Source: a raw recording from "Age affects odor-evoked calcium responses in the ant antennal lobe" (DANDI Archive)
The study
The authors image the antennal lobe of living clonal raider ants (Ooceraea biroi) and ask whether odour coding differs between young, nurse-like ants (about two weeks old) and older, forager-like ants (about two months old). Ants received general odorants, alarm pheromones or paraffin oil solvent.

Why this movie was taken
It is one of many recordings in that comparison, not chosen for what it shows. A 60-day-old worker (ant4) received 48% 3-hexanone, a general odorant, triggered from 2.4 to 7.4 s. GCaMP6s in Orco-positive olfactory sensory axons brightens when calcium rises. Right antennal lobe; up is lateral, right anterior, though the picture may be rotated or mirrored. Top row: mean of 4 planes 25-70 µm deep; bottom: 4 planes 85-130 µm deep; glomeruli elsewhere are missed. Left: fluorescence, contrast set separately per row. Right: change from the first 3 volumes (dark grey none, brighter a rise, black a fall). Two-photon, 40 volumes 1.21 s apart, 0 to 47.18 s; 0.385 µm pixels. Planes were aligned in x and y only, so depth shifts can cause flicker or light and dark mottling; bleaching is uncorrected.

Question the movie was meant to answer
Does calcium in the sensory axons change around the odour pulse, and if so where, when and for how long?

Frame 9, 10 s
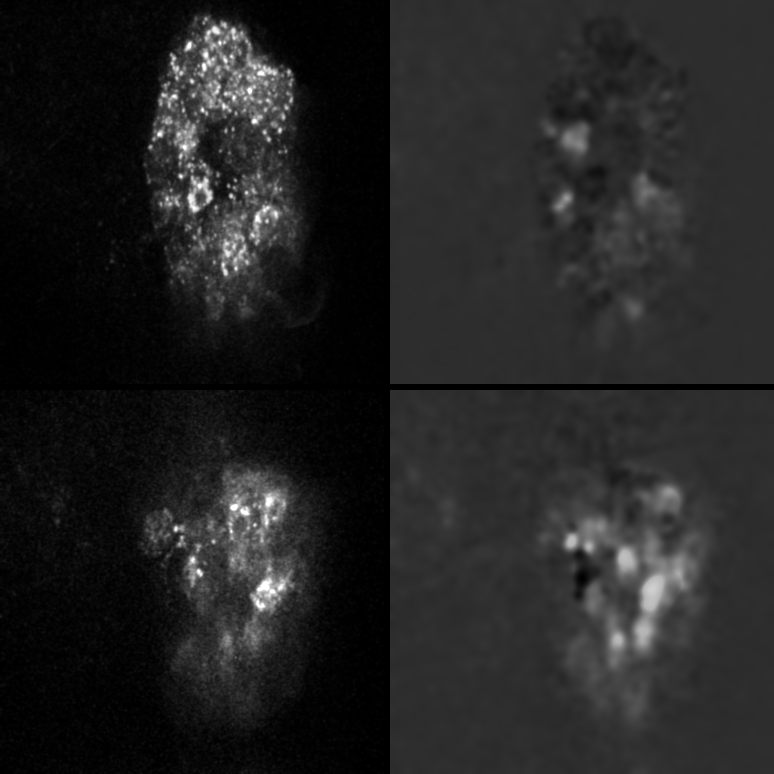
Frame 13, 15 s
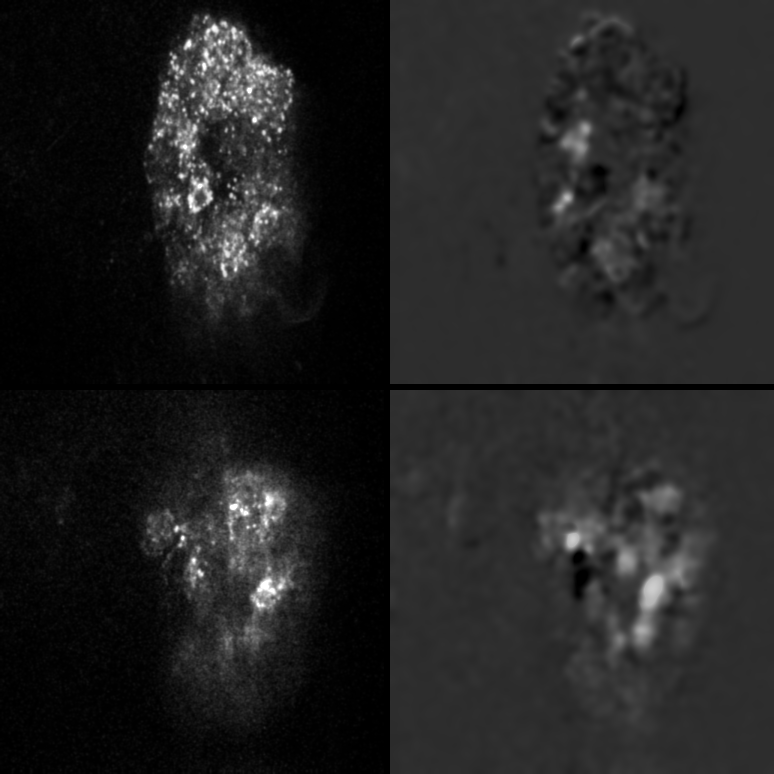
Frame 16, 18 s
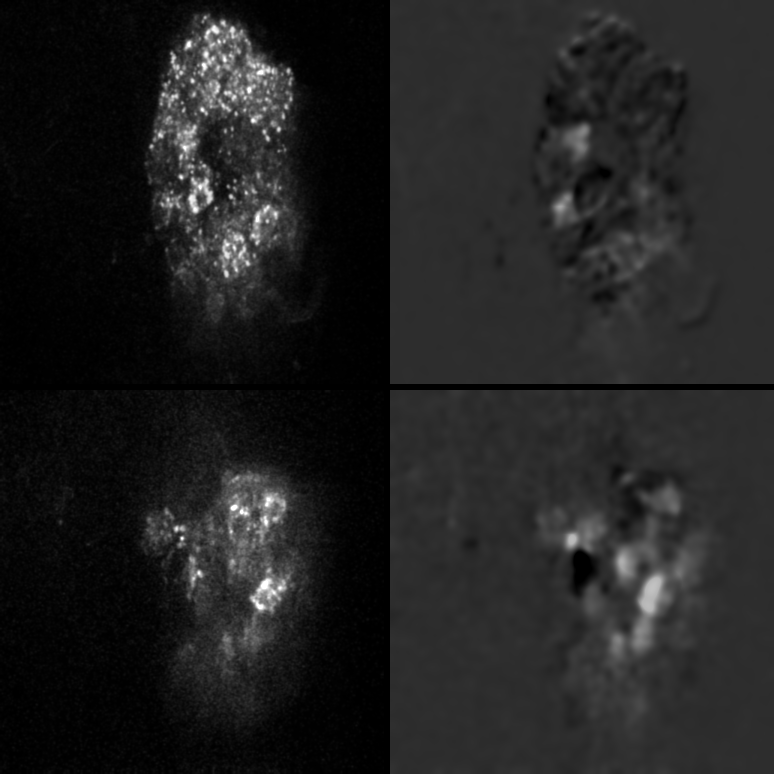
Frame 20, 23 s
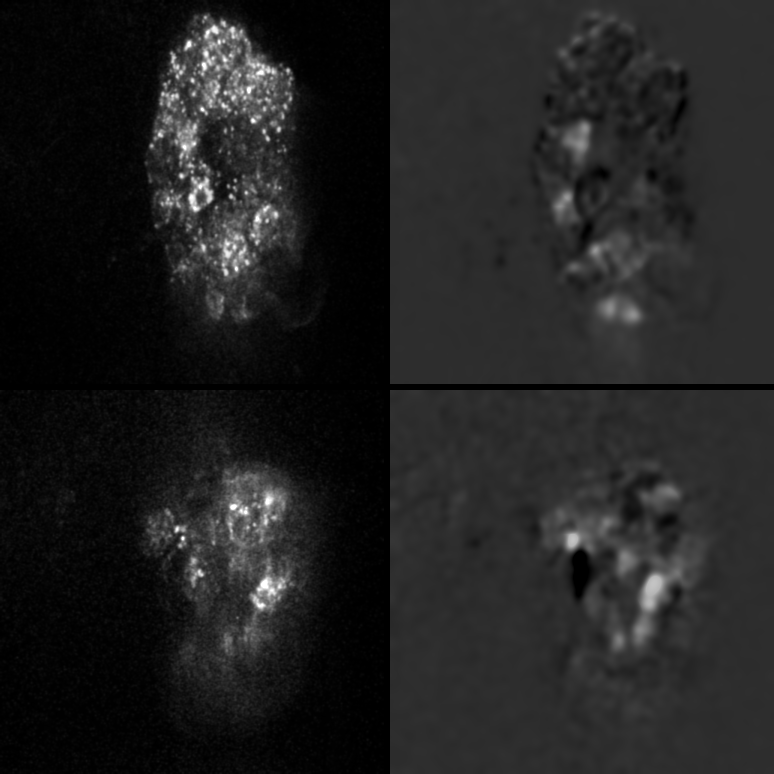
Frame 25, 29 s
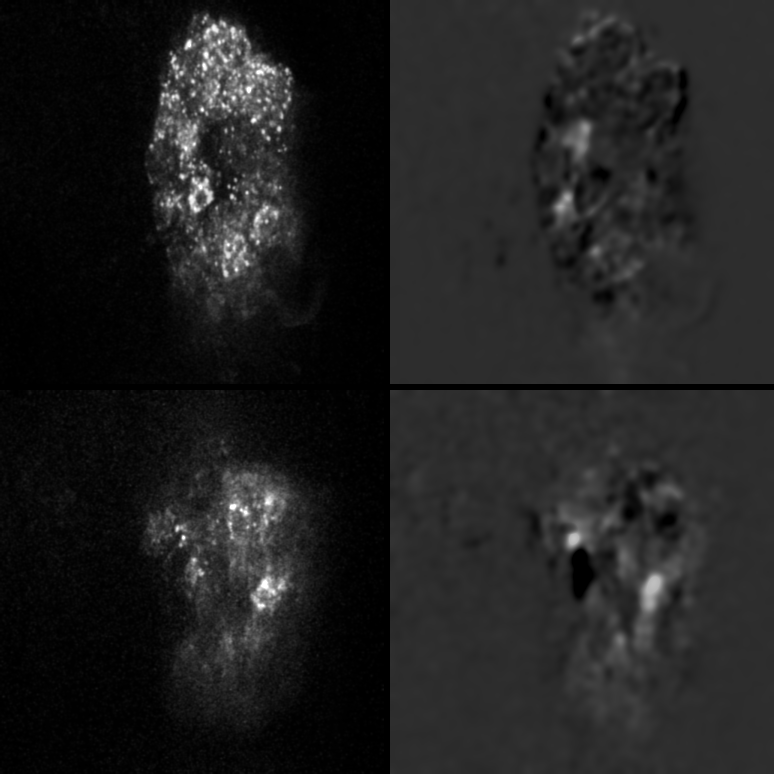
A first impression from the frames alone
Sensory axons switch on in one step after the odour pulse, then hold a plateau for tens of seconds. Seen: both patches are near baseline at 8 s, jump together at 10 s (about 2 s after the pulse ended), stay nearly flat through about 29 s, survive the strong mottling at 30-35 s and fade by 45-47 s. The deep anterior glomerulus instead starts at 6 s and decays steadily. Earlier notes record the same onset volume in a second 3-hexanone trial and none in this ant's alarm-pheromone trial. Known: some insect olfactory neurons fire to falling odour. Inference: these may be offset-responding or late-recruited receptor types, so the end of an odour could have its own glomeruli. A one-volume step followed by a plateau is also what a lasting displacement would give, but repetition at the same time argues against that unless movement is itself locked to the odour.

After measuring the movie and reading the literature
Late, lasting odour response in one ant's glomeruli
In both 3-hexanone trials of one old ant, three small sites of smell-nerve endings switched on about 3.6 s after the first sites had responded, rose mostly within one or two 1.2-s scans and stayed on for about 20 s or more; whether they answer the odour late or answer its end is untested.

The tests that would settle cause could not be run: no pulse-length series, antennal odour measurement, solvent movie, structural marker or full stack was available. What follows is a description from one ant.

The observation is real. Two shallow posterior patches stay near or below baseline through frame 8 (8.5 s) and rise at frame 9 (9.7 s), to +33% and +58%; a deeper third site rises to +155%. All three do so in both 3-hexanone trials: 6 of 6 site-trials. None steps in the alarm-pheromone trial, where patch A ranges from +5 to -19% and the deep spot only creeps up, to nearly +30% late on. Two other old ants show no matching group, though glomeruli were not matched.

Two parts of the note need narrowing. The rise is mostly within one or two volumes, not strictly one step, and the deep anterior glomerulus also holds a long plateau, so the late start is the distinctive part. One patch has faded by 47 s; the other has not.

Could processing have made it? Each row averages four planes 15 um apart, aligned only sideways, so a depth shift can bring unseen structure into view. In the main movie the shallow lobe's texture does not change at the step. In the repeat it does, and it changes again near the plateau's end, so the repeat is weaker evidence than it looks; there the patches nonetheless persist after the texture recovers. Sequential plane scanning shifts times by less than one volume, whereas the delay is three volumes within the same planes. Smoothing and the 8-bit display affect amplitude, not timing. I put calcium at about 88%.

The offset interpretation is open but not favoured. The 2.4-7.4 s window is valve time; nothing responds before frames 5-6. All 19 early maxima in the two trials (11 and 8, not all independent) peak at frame 9 or later, and estimated drive is highest at frame 9 in 5 of 6 estimates. That suits late recruitment by a strong, 48% odour. Against this, one estimate in the repeat and all three in another ant put the peak at frame 8, and drive falls soon after frame 9. Small dips before the step are statistically weak. I give late recruitment about 55% and OFF about 25%.

The source paper measures peaks and areas, not onsets, and notes one slow decline in PGb. The nearest work opened is in locust, where delayed and offset motifs arise in sensory neurons; fly axons show off and prolonged classes, and ant projection neurons late peaks. What remains new is one instance in one ant, of a known kind.

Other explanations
1) OFF response to odour end (about 25%). For: abrupt start near the possible end of the pulse, and the contrary input estimates above; frame 8 is below baseline in 6 of 6 site-trials. Against: early maxima still rising; averaged over frames 6-8 the dips are not firm and not uniform (main: 3 of 5 maxima negative, z +2.0 to -2.6; repeat: 4 of 4 negative, z -0.1 to -1.9). Untested: pulse length.
2) Depth displacement (about 10%). For: in the repeat, lateral-lobe correlation drops at the onset itself (0.953 to 0.838), and again (0.849 at frame 24, 0.761 at frame 27) as the patches fall at frames 26-28; the deep spot's before/after images correlate poorly (0.36, 0.18); deep-plane correlation also slides from 0.951 to 0.882 over frames 6-9 in the main movie, though real responses would do this too; the alarm trial's patch A follows motion (r 0.51). Against: no jump in the main movie's shallow lobe; in the repeat correlation recovers to 0.97 by frame 14 with the patches up; the nearby dark structure dims earlier, and outlasts the spot in the repeat.
3) Lingering odour or indicator saturation prolonging the plateau (contributes, about 50%; compatible with the others): the deep anterior glomerulus is held too.
4) Network drive onto axons (about 10%): untested.
5) Display saturation or repeated frames: about 0.05% saturated pixels; all frames differ. Bleaching cannot give a local rise.

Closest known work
Nearest: PMC9925048 (opened), locust olfactory neurons with excitatory, delayed, offset and inhibitory motifs. Same: late and offset types already in sensory neurons, odour-dependent. Differs: spikes at the antenna, 1-4 s pulses.
PMC5960692 (opened): fly sensory axons in glomeruli sorted into on, off and prolonged by calcium imaging, 10 s pulses; most positive responses ended within the recording.
PMC2841603 (opened): Camponotus projection neurons, some peaking several hundred ms after odour end with prolonged tonic components; second-order cells.
PMC5696509 (opened): fly sensory-neuron dynamics depend on odorant and neuron; slow returns.
PMC11265976 (opened): same dataset, slow decline in PGb.
PMC5186757 (search listing only): cockroach ON and OFF receptor neurons.
Left as new: only the instance, a late response held about 20 s or more in ant sensory axons, in one animal.

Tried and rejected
Displacement as sole cause: structural correlation far from the patches; rejected for the main movie, not excluded as a contributor in the repeat. Bright/dark pair from a shift: time courses differ. Suppression before the step: not firm, not claimed. Single shared population: not supported. Late steppers in other old ants: one has credible onsets at frames 6-8, with an isolated frame-10 hit outside the lobe; the other frames 5-6, listing cut off. Earlier Hart et al. ant alarm paper: not retrieved.

